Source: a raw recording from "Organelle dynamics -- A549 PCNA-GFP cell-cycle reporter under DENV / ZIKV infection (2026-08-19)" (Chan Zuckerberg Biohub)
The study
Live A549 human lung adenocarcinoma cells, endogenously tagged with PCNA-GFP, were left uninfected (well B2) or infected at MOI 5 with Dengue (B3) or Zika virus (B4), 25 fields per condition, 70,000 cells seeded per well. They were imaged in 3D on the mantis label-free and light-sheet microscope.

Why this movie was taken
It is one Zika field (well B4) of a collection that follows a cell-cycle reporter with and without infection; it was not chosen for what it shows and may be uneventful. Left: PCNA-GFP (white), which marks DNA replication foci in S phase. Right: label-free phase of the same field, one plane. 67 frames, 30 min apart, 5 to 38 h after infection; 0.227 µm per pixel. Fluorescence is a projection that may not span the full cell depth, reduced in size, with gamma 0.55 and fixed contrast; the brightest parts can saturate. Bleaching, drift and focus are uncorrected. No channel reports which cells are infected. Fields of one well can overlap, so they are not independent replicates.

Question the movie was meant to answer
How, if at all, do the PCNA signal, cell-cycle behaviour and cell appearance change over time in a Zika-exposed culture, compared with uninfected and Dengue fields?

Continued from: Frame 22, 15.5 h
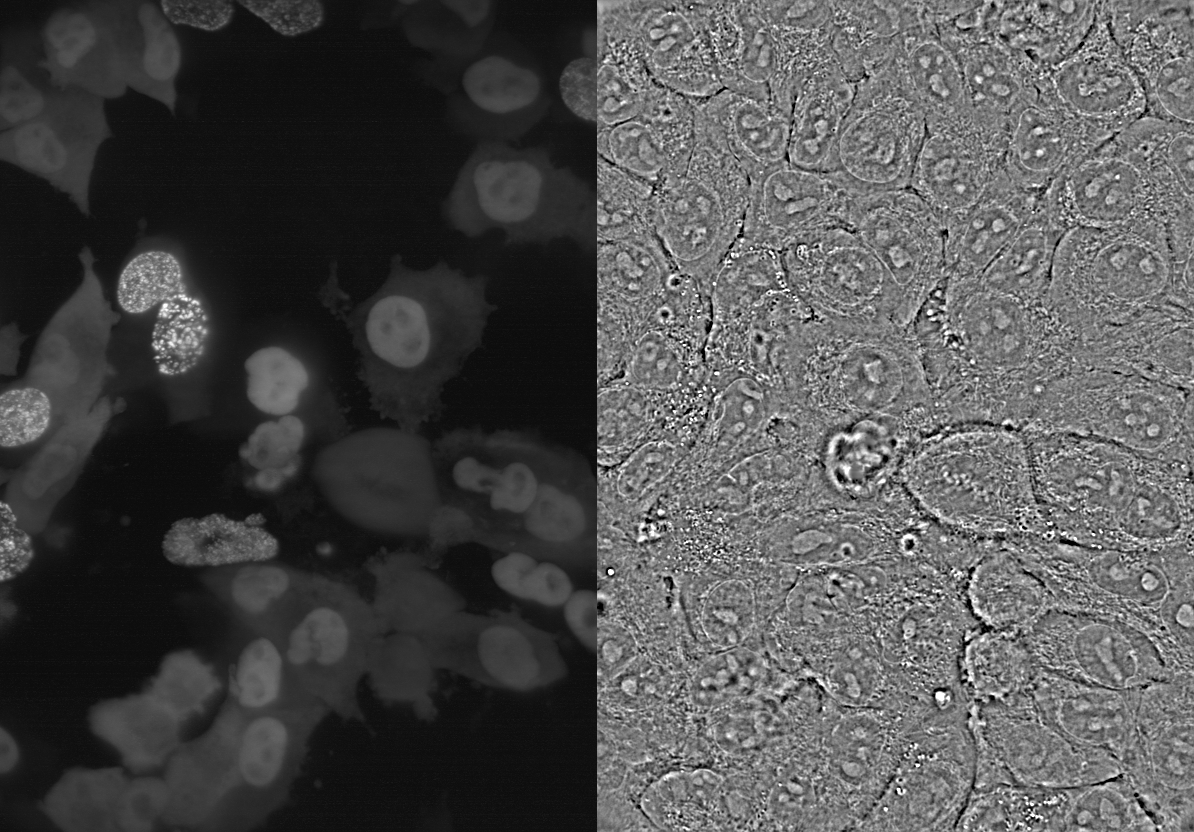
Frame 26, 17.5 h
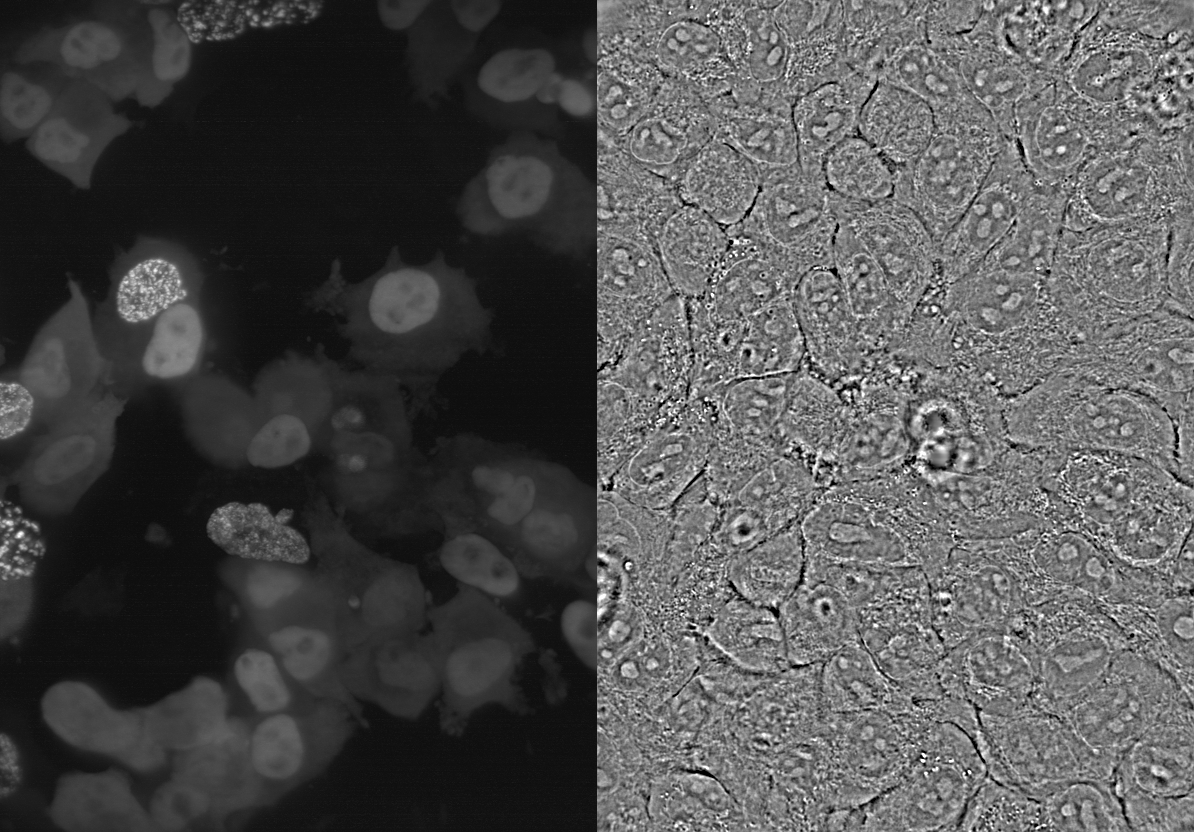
The culture is still finishing S phase and dividing at 17.5 h. The upper central nucleus is intact at 16.0 h, but by 16.5 h its envelope has broken down and PCNA fills the cell; two daughters are present by 17.5 h, so its G2 lasted roughly 1 h after the last spots cleared. The cell in metaphase at 15.5 h has divided by 16.0 h and is rebuilding dim nuclei. Phase shows other rounded cells with chromosome plates at 17.0 h, so weakly tagged cells also divide. The lower-left daughters born at 15.0 h still hold bright PCNA throughout the cell, with no sharp nuclei after 2.5 h, a slower recovery than the central daughters showed.

In the touching pair, the lower nucleus drops to scattered spots at 16.0 h and is smooth by 16.5 h, making S about 10 h. Its partner is still replicating. The two lie within what looks like one PCNA-lit cytoplasm, so they may share a cell while finishing S at different times. The budded nucleus also remains in S.

The dim nucleus beside the upper central cell is smooth and intact from 16.0 h onward. The apoptotic globules separate from it and by 17.5 h overlap a neighbouring cell, which may be engulfing them. Zika-specific arrest is still not evident.

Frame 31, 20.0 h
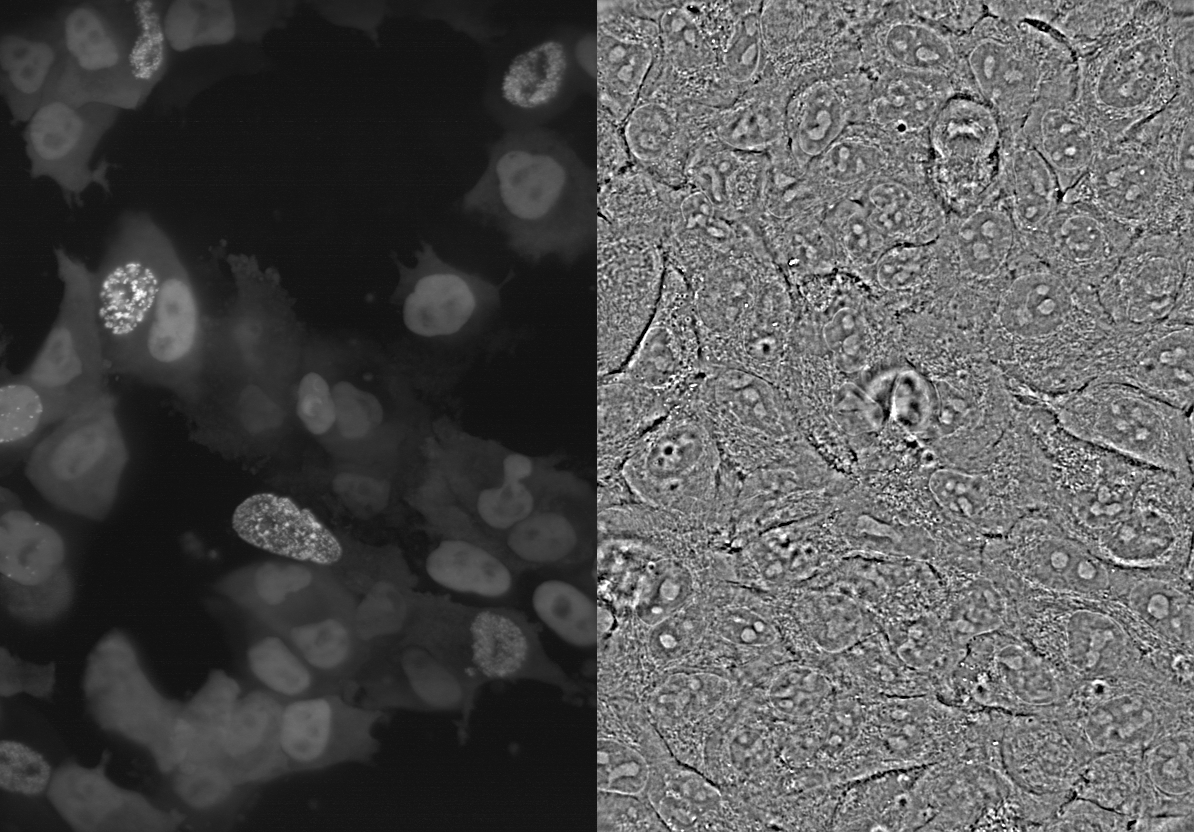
Replication both starts and finishes in this interval. Three nuclei switch from smooth to focal PCNA: one at the lower right and an elongated one near the upper edge by 18.5 h, and one at the upper right by 19.0 h, so cells still cross from G1 into S. A left-edge nucleus with large late-S clusters loses nearly all of them between 18.0 and 18.5 h, yet sparse spots remain at 20.0 h, perhaps the last replicons or repair sites. The left-edge nucleus above it coarsens, then has only a few spots left at 20.0 h.

In the touching pair, the upper nucleus now reaches late S. Its neighbour, smooth since 16.5 h, is still undivided, making this the longest G2 seen so far (at least 3.5 h); one slow cell does not establish a Zika-induced arrest. Weakly tagged cells still divide, including one in anaphase at 20.0 h. The lower-left daughters still show no sharp PCNA-filled nuclei 5 h after division.

The irregular nucleus is still replicating after 8 h, but its bud now lies flush with it, weakening the micronucleus reading.

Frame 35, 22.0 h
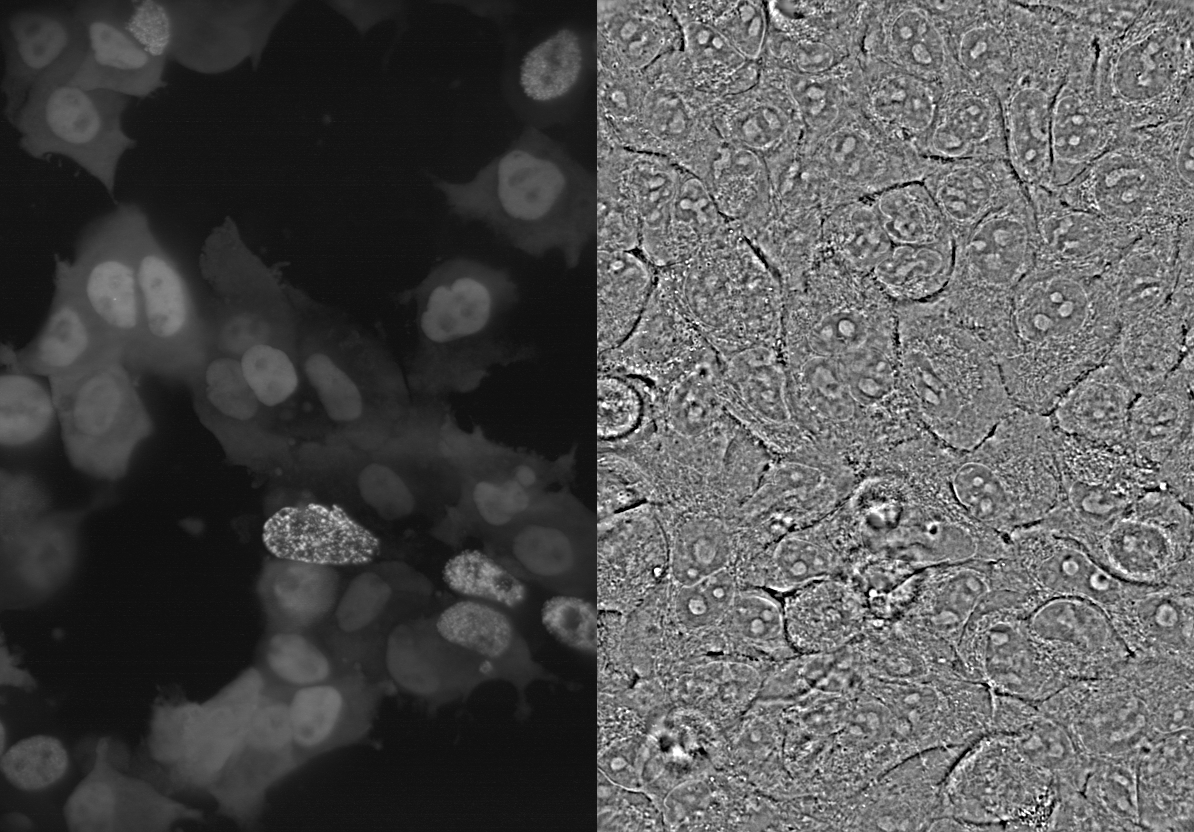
Replication is completing and restarting in different cells at 22 h. In the touching pair, the upper nucleus thins its coarse clusters by 21.0 h, keeps only sparse spots at 21.5 h and is almost smooth at 22.0 h, ending an S phase of about 15 h. Its partner, undivided since finishing S at 16.5 h, has now waited 5.5 h. In fused cells, a G2 nucleus waits for one still in S, so binucleation could explain this delay without Zika. The left-edge nucleus that was losing its last spots at 20.0 h has rounded with dispersed PCNA by 22.0 h, entering mitosis after about 1.5 to 2 h.

Two smooth nuclei at the lower right load PCNA foci together by 21.5 h, entering S. They have sat together, smooth, since 5 h, so this G1 lasted at least 16 h. The irregular nucleus remains in S after 10 h, with its bud still attached. Weakly tagged cells divide at the right edge.

Below the irregular nucleus, two neighbouring smooth nuclei, apparently in one cytoplasm, are drawn together at 21.0 h in a rounded, vesiculated cell, and by 21.5 h both outlines are lost. Abnormal mitosis of a binucleate cell or death is possible. A lower-left refractile body yields no obvious daughters over 1.5 h, probably another death; neither identifies Zika as the cause.

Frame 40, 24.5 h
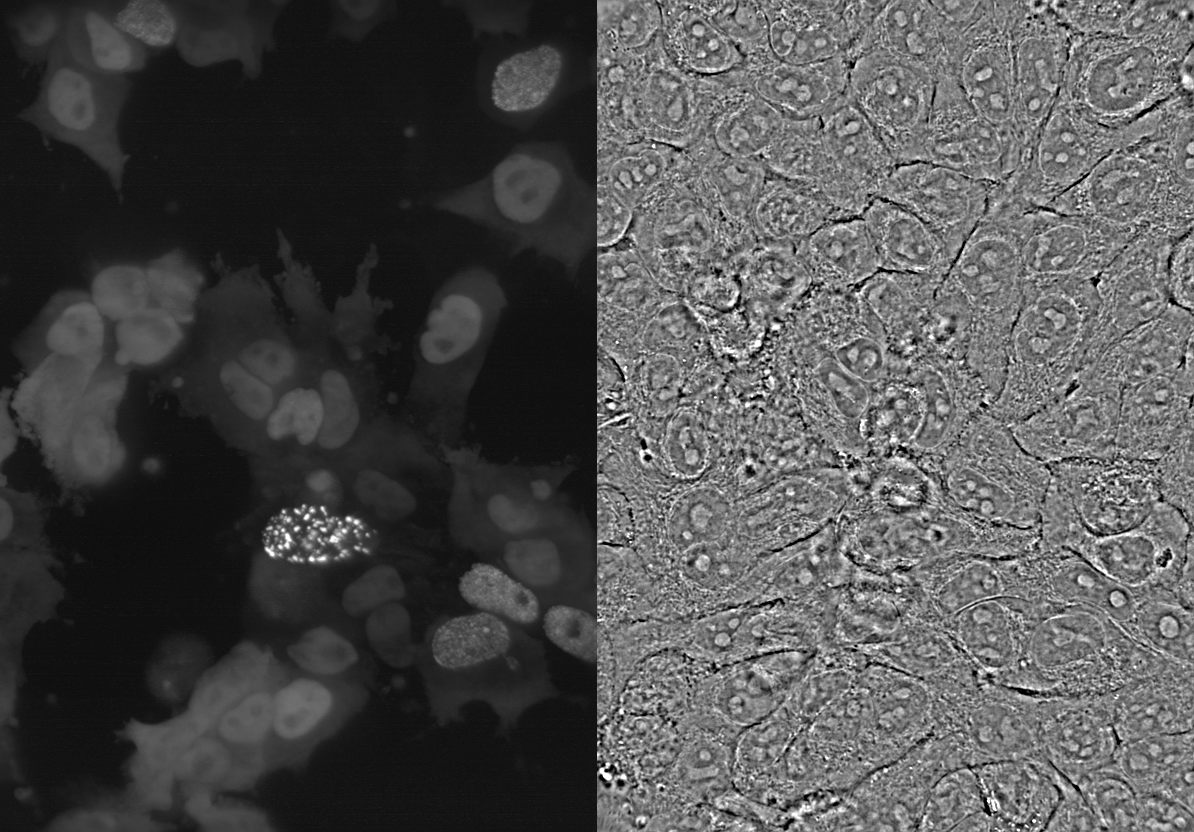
The touching pair of nuclei shares one cell, and that cell has now gone through mitosis. Both nuclei are smooth at 22.5 h, distort together at 23.0 h, and by 23.5 h have dissolved into a single large round cell filled evenly with PCNA. The lower nucleus, which finished S at 16.5 h, therefore waited about 6.5 h while its partner completed replication, so binucleation explains the delay without invoking Zika. By 24.5 h the cell has split into what look like three blebbing lobes, probably a multipolar division driven by extra centrosomes; their separation is not yet certain. The rounded left-edge cell has given ruffled, spreading progeny by 23.0 h.

The irregular nucleus finally reaches late S, its fine foci merging into large, bright clusters after about 12.5 h of replication. The upper-right and lower-right nuclei are still replicating.

The cell below the irregular nucleus blebs at 22.5 h but remains as a dim cell, so its death is unconfirmed. PCNA-positive fragments enter at the upper left at 22.5 h, lie close to the rounded binucleate cell at 23.5 to 24.0 h and are no longer separate at 24.5 h, probably drifting apoptotic remains.

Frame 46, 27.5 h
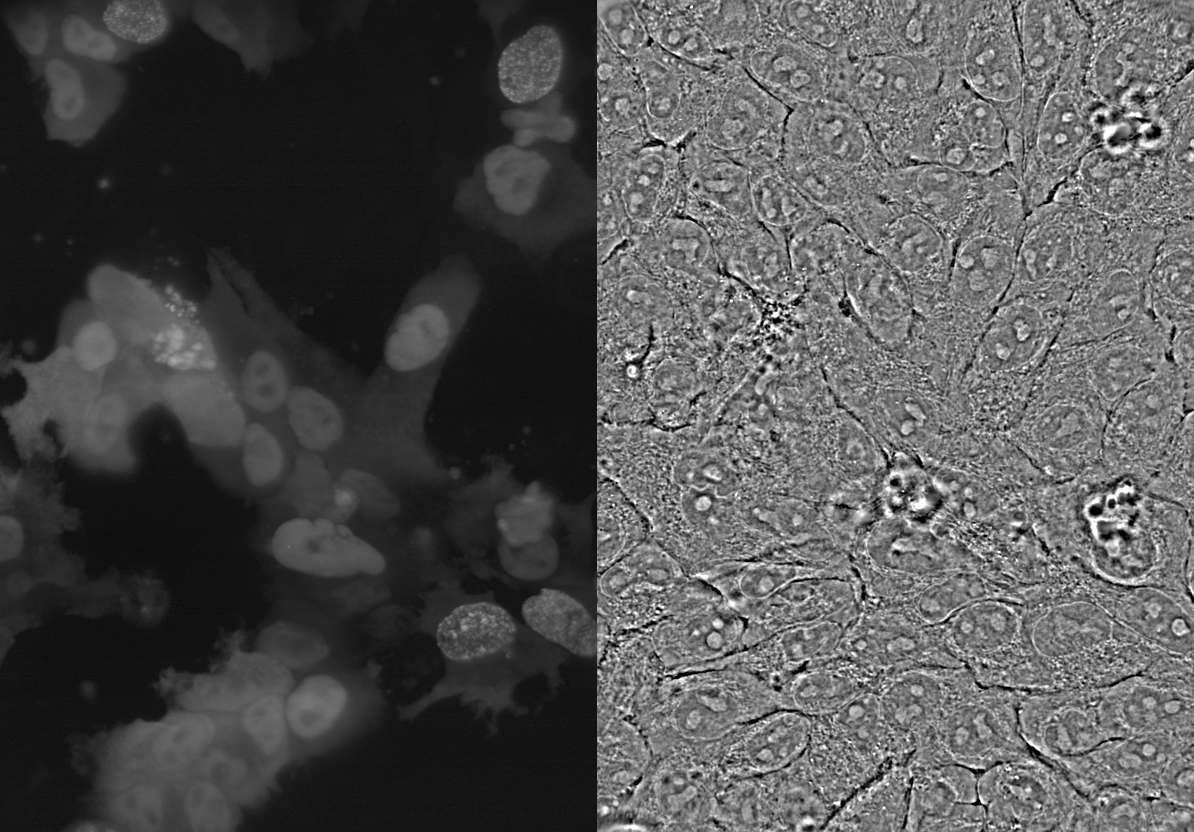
Cell death is now more evident than at any earlier time, while replication continues in surviving cells. Beside the central group of nuclei, a brighter lobed nucleus is gone by 25.0 h and a refractile, vesicular cluster takes its place. Followed back, it is probably the sister of the cell that died at 13.5 h, so both daughters of the 10 h division appear to be lost. At the right, a cell turns granular and refractile at 25.0 h and its PCNA breaks into clumps; this is the daughter that kept a folded nucleus after the 6.5 h division. Inherited division errors are therefore a plausible cause for both, and Zika cytopathic effect another; infection is unmarked. A third refractile body enters at the upper-right edge at 26.0 h, so that cell died elsewhere.

The binucleate cell's progeny spread by 25.5 h, but bright PCNA globules collect on their upper edge from 25.0 h, gather between two smooth lobes and persist. Possibly a third, chromosomally unbalanced daughter has fragmented. Uptake of the apoptotic fragments that drifted beside this cell at 23.5 to 24.0 h is an equal alternative.

The irregular nucleus sheds most clamps by 25.0 h and is nearly smooth at 25.5 h, ending an S phase of about 13.5 h. It remains intact and lobed 2 h later, presumably in G2. One lower-right nucleus develops coarser foci, moving deeper into S.

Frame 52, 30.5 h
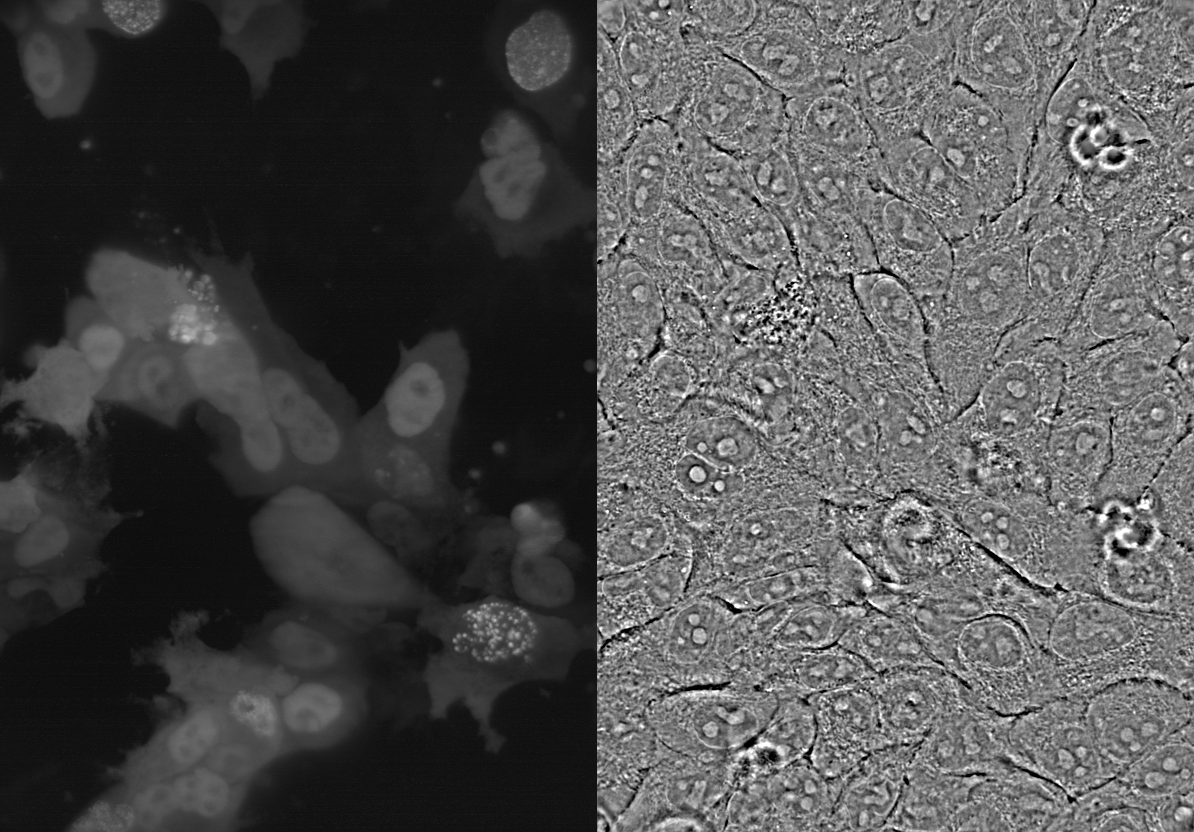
The cell with the irregular nucleus has probably entered mitosis. Its nucleus stays smooth and lobed through 30.0 h, then by 30.5 h its outline is gone and PCNA fills a large, still elongated cell, as expected just after nuclear envelope breakdown. This supports the earlier G2 reading and gives a G2 of about 4.5 to 5 h, slower than most cells followed here but not an arrest.

The lower-right nucleus exchanges fine foci for larger, separate clusters, reaching late S, while the upper-right one is still replicating after about 11.5 h. A smooth lower-left nucleus gains bright clumps at 28.0 h that stay inside its outline through 30.5 h, so it has probably entered S, although neighbouring cells overlap it.

The apoptotic remains at the right and upper right condense, while the central remains fade, perhaps through clearance by neighbours; new granular PCNA material appears below a smooth nucleus by 29.0 h. Fewer bright nuclei are in S than at 5 h, which could reflect crowding as readily as Zika.

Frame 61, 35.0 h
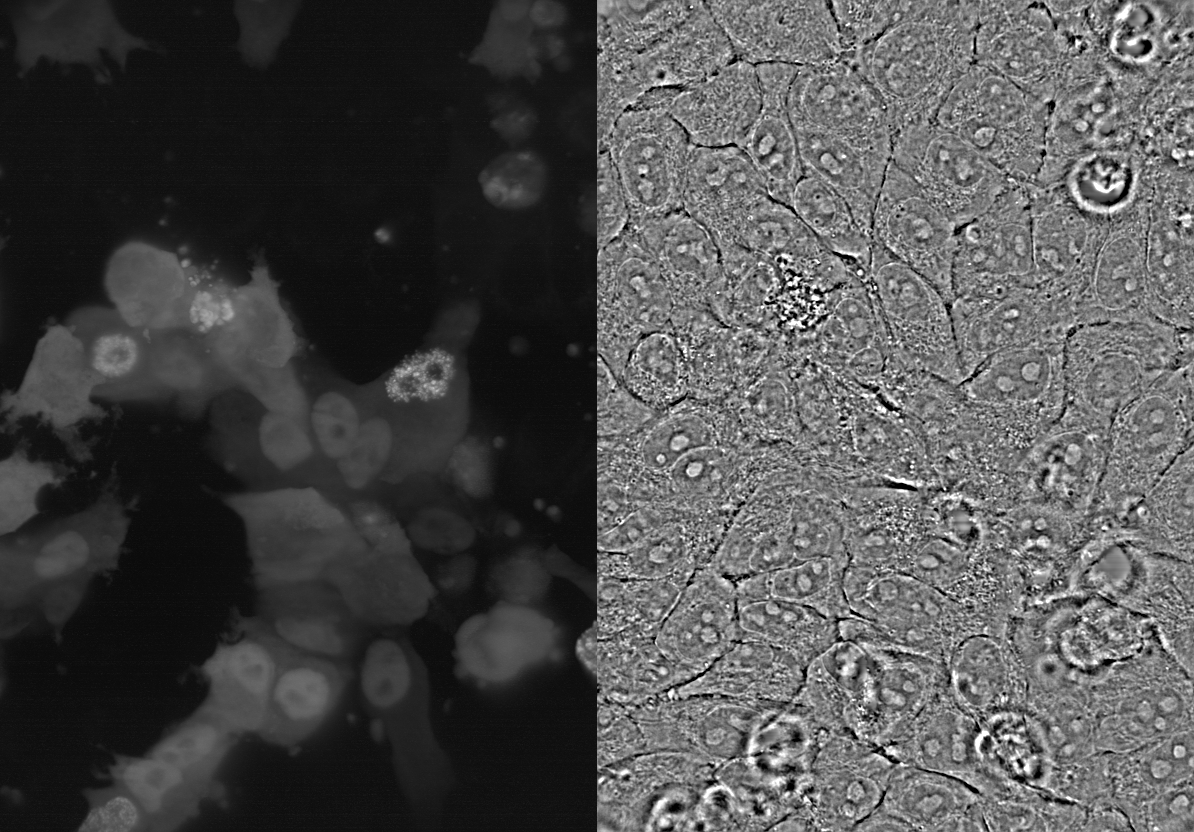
Cell death is now spreading through the layer and reaches cells in S phase, while survivors still start S phase and divide. At the upper right, a nucleus that had stayed smooth since the start collapses between 31.5 and 32.5 h beside older remains and becomes a granular round body. Above it, the S-phase nucleus is still focal at 31.5 h and gone at 32.0 h, replaced by a blebbing, granular mass. The lower-left nucleus that gained foci at 28.0 h also disappears into such a mass by 33.0 h. A smooth-nucleated cell at the right blebs at 31.5 h as its nuclear PCNA condenses, then swells into a round body with a large clear vacuole by 33.0 h and yields no daughters. This rise fits late Zika cytopathic effect, but infection is unmarked and crowding could contribute.

The irregular-nucleus cell divides by 31.0 h, confirming mitosis; its daughters spread, yet by 35.0 h PCNA is still diffuse without distinct nuclei, perhaps from poor nuclear reassembly or import. The lower-right nucleus sheds its late-S clusters by 31.0 h. Its cell is round and blebbing at 35.0 h, so mitosis or death is possible. Two smooth nuclei enter S, at the left by 32.0 h and right of centre by 34.0 h, so there is no field-wide G1 arrest.

